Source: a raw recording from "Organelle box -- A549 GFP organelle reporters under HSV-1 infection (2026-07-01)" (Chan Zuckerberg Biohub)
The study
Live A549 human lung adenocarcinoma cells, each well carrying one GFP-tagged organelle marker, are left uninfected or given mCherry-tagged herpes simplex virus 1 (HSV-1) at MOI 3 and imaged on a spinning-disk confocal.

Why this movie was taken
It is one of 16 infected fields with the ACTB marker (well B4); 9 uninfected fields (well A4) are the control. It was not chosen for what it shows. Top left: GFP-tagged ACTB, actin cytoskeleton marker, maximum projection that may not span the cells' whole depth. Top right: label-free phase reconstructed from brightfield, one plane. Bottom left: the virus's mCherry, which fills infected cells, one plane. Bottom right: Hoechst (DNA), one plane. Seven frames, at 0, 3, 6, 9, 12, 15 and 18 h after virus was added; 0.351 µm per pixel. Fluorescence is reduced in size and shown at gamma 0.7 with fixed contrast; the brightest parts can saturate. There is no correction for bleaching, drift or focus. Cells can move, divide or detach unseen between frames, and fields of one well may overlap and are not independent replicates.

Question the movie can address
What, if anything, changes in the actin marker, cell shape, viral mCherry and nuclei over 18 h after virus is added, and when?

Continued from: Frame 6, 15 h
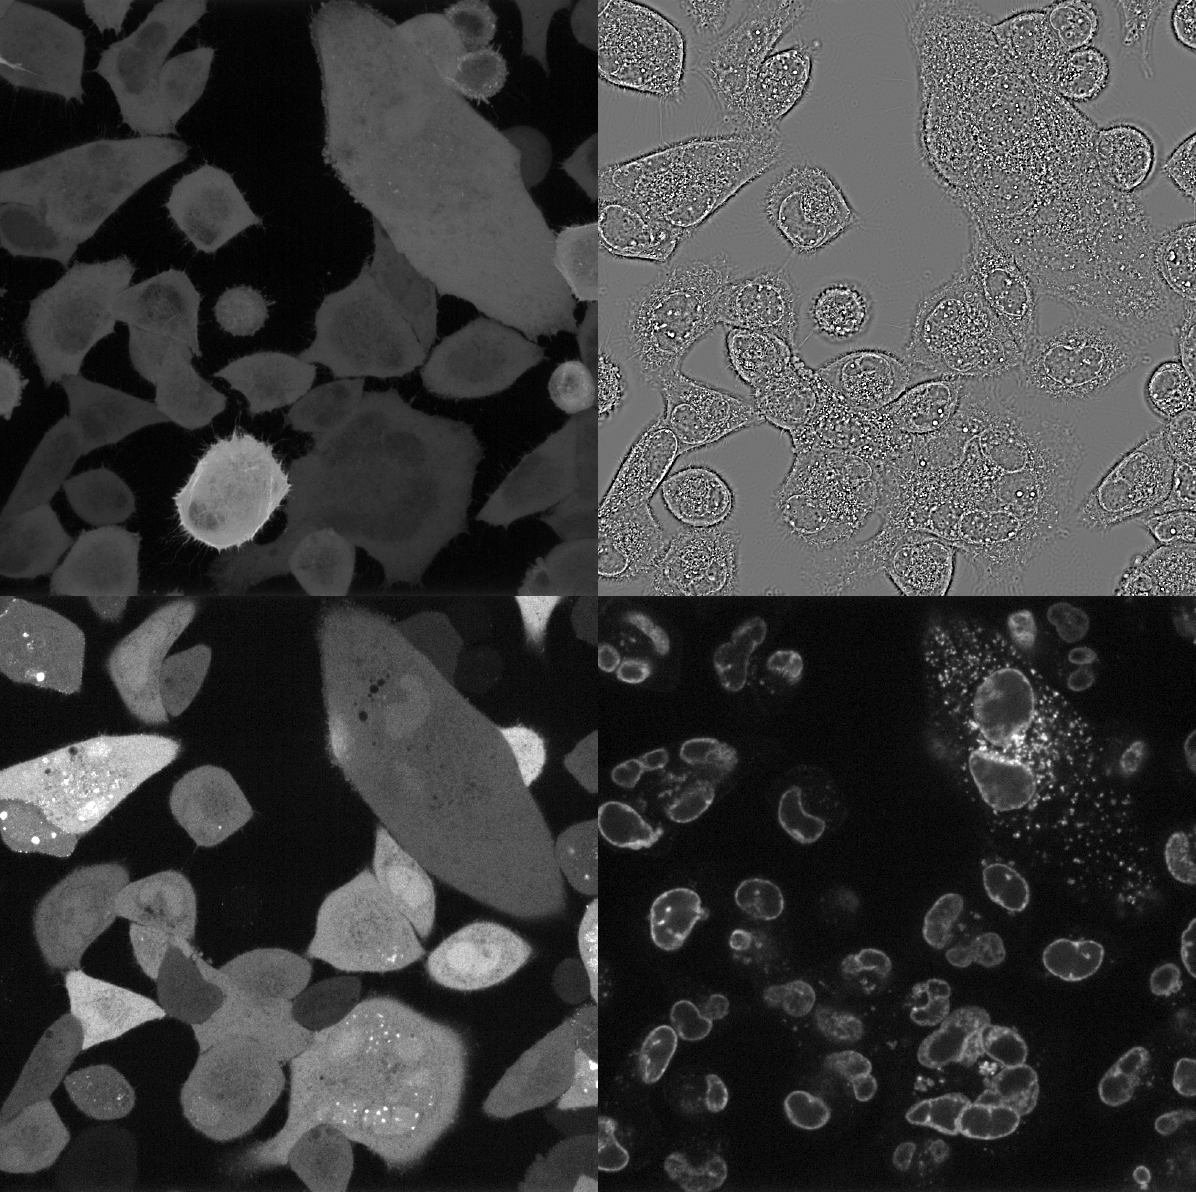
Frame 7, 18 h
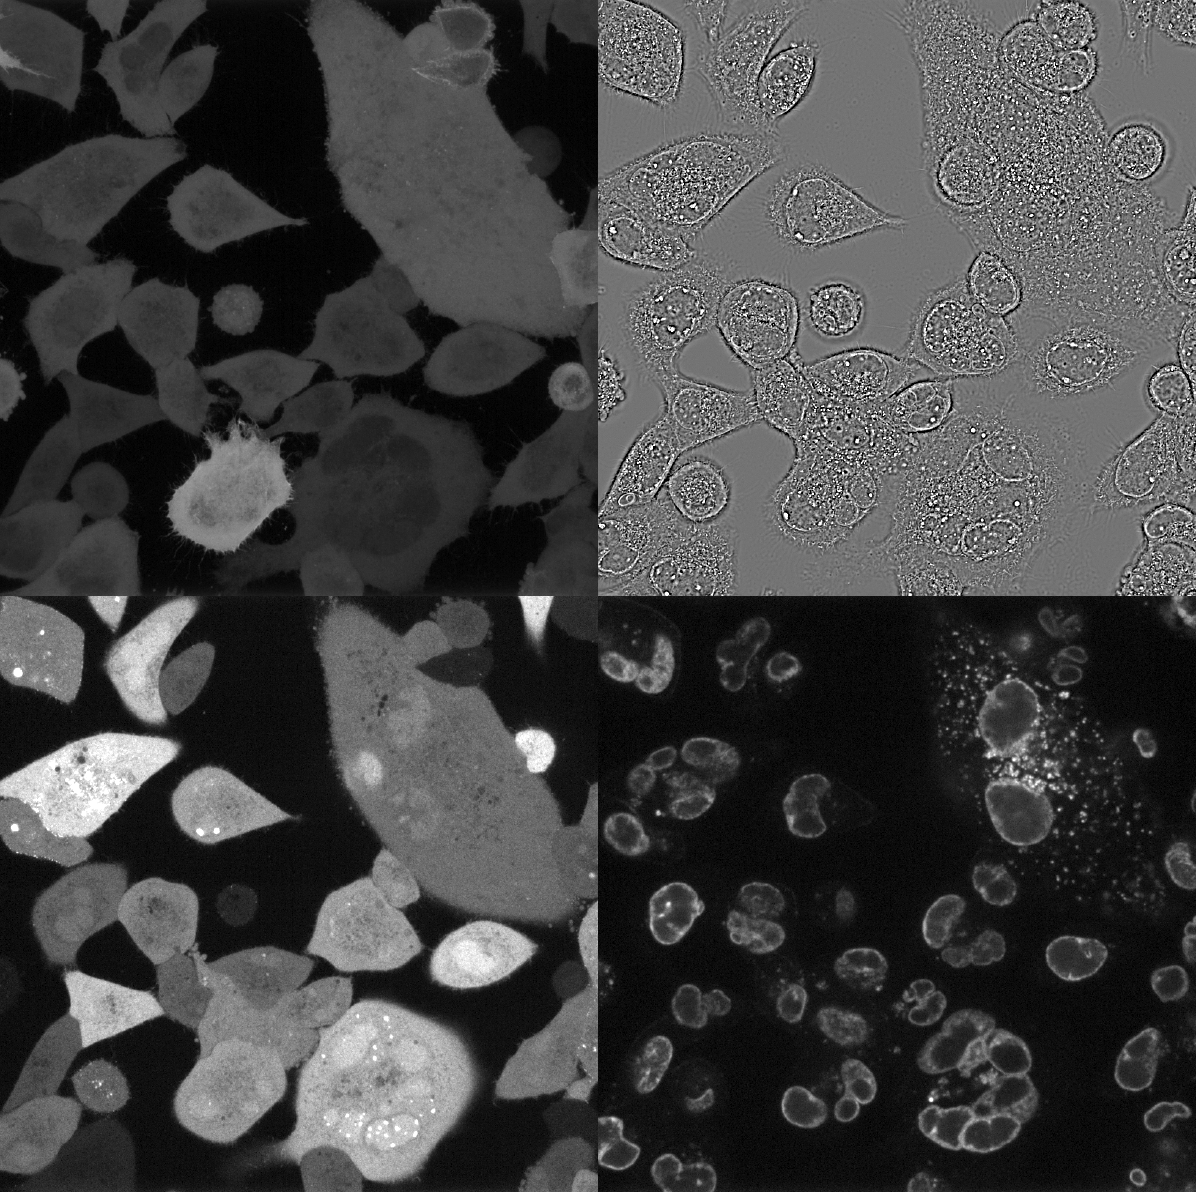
Viral expression is still building in slower cells: the giant flat cell gains mCherry, a dim spindle beside the central cluster rises nearly fourfold, and the multinucleate cell, already faintly filled at 9 h, doubles to become one of the brightest, while the long left cell has levelled off. The rounded cell I called nearly mCherry-free now fills faintly, so it was probably infected but slow. In the multinucleate cell, several nuclei now outshine the cytoplasm and keep Hoechst-bright rims, extending the pattern of nuclear reporter accumulation around displaced chromatin.

Actin remodelling continues cell by cell. The isolated diamond-shaped cell becomes a teardrop with one long tail as its mCherry rises, and the GFP-bright cell extends ragged projections toward its neighbours while its last distinct flank bundles fade into haze. Meanwhile a small cell beside the giant one shrinks and rounds, and small cells at the giant's upper edge keep GFP-ACTB-rich rims as they gain mCherry, one blebbing and one drawn out to a point.

Most cells remain attached and intact at 18 h. GFP-ACTB brightness within cells is about 30% below 0 h, against 0 to 20% in uninfected fields, so bleaching alone probably does not explain it. Reduced host synthesis is one guess; total marker still does not report filament loss.

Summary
GFP-ACTB shows an A549 sheet whose actin holds cells flat and joined while HSV-1 takes over nuclei and gene expression. At 0-3 h the sheet was nearly confluent, no cell filled with mCherry, and some cells were closing a gap. By 6 h many cells had retracted (cover 96% to 82%), leaving fine strands, while only about three clearly showed mCherry; one of these already had a hollow, rimmed nucleus, and Hoechst had fallen by about half in the nuclei followed. At 9 h cover was 59%, contacts were largely lost, mCherry was widespread but uneven, and several nuclei were hollow, probably because viral replication compartments displaced host chromatin. From 12 h mCherry rose strongly, hollow nuclei became common and retraction stopped. Some cells re-extended tapered ends, a cell that had blebbed at 3 h spread again, and the giant cell, narrowed at 9 h, broadened, bringing cover to only 66% by 18 h. The GFP-bright pair became one compact outline by 12 h and lost most bundles at 15 h and the rest by 18 h. By 18 h slow cells had filled, including the rounded one, and several nuclei outshone their cytoplasm. Most cells stayed attached, so infection remodelled the sheet without destroying it.

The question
The movie answers it for this field, and the controls help with cause. Cell shape changes first, with limited rounding at 3 h and broad retraction at 6-9 h. mCherry is faint at 6 h, widespread at 9 h and strong from 12 h. Nuclei dim in Hoechst by 6 h, when the first is hollow; several are hollow at 9 h, and rims are common by 12-18 h. Actin follows shape, with contacts lost and retraction fibres present at 6-9 h, then bundle loss in one bright cell at 15-18 h. Three uninfected fields did the opposite: cells stayed flat, cover rose to 96-98%, nuclei increased about 1.4- to 1.7-fold with mitoses, and neither mCherry filling nor hollow nuclei appeared. Two other infected fields retracted on the same schedule, and nuclear number did not grow in any of the three. The retraction therefore goes with the infected well, although one well per condition cannot exclude an effect of the inoculum itself. In-cell GFP fell 30-42% in infected fields against 0-20% in uninfected ones, more than bleaching explains, but GFP-ACTB reports monomer too, so general filament loss is not shown.

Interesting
1. Cells retract before mCherry is detectable, then stop and partly re-spread while expression rises. An early viral product or signalling response could alter contractility or adhesion; host shutoff lowers adhesion proteins by 8 h in fibroblasts (PMC7925104), yet there classical rounding fails when late protein synthesis is blocked (PMC10317221), so early retraction may be a separate process. I am confident of the sequence and its absence from uninfected fields, not of the mechanism. Compare UV-inactivated virus and mock inoculum, imaging every 10 minutes with a contractility inhibitor.

2. Several rimmed nuclei outshine the cytoplasm in mCherry, and some keep compact Hoechst-bright spots at the rim that roughly match dense bodies in phase. Chromatin and perhaps nucleoli may be pushed aside, opening space for reporter; growing replication compartments are known to marginalise chromatin (PMC6832731). The earlier Hoechst loss, before most hollows, is unexplained. I am moderately sure of the displacement, less of nucleolar identity. Image z-stacks with ICP8 and nucleolin staining, with and without a viral polymerase inhibitor.

3. The giant cell fills only from 12 h, whereas the multinucleate cell is faint at 9 h like many others yet ends among the brightest. Large volume may dilute early reporter while extra nuclei later add templates. This is speculative, from two cells. Measure total mCherry against volume and nuclear number across fields.

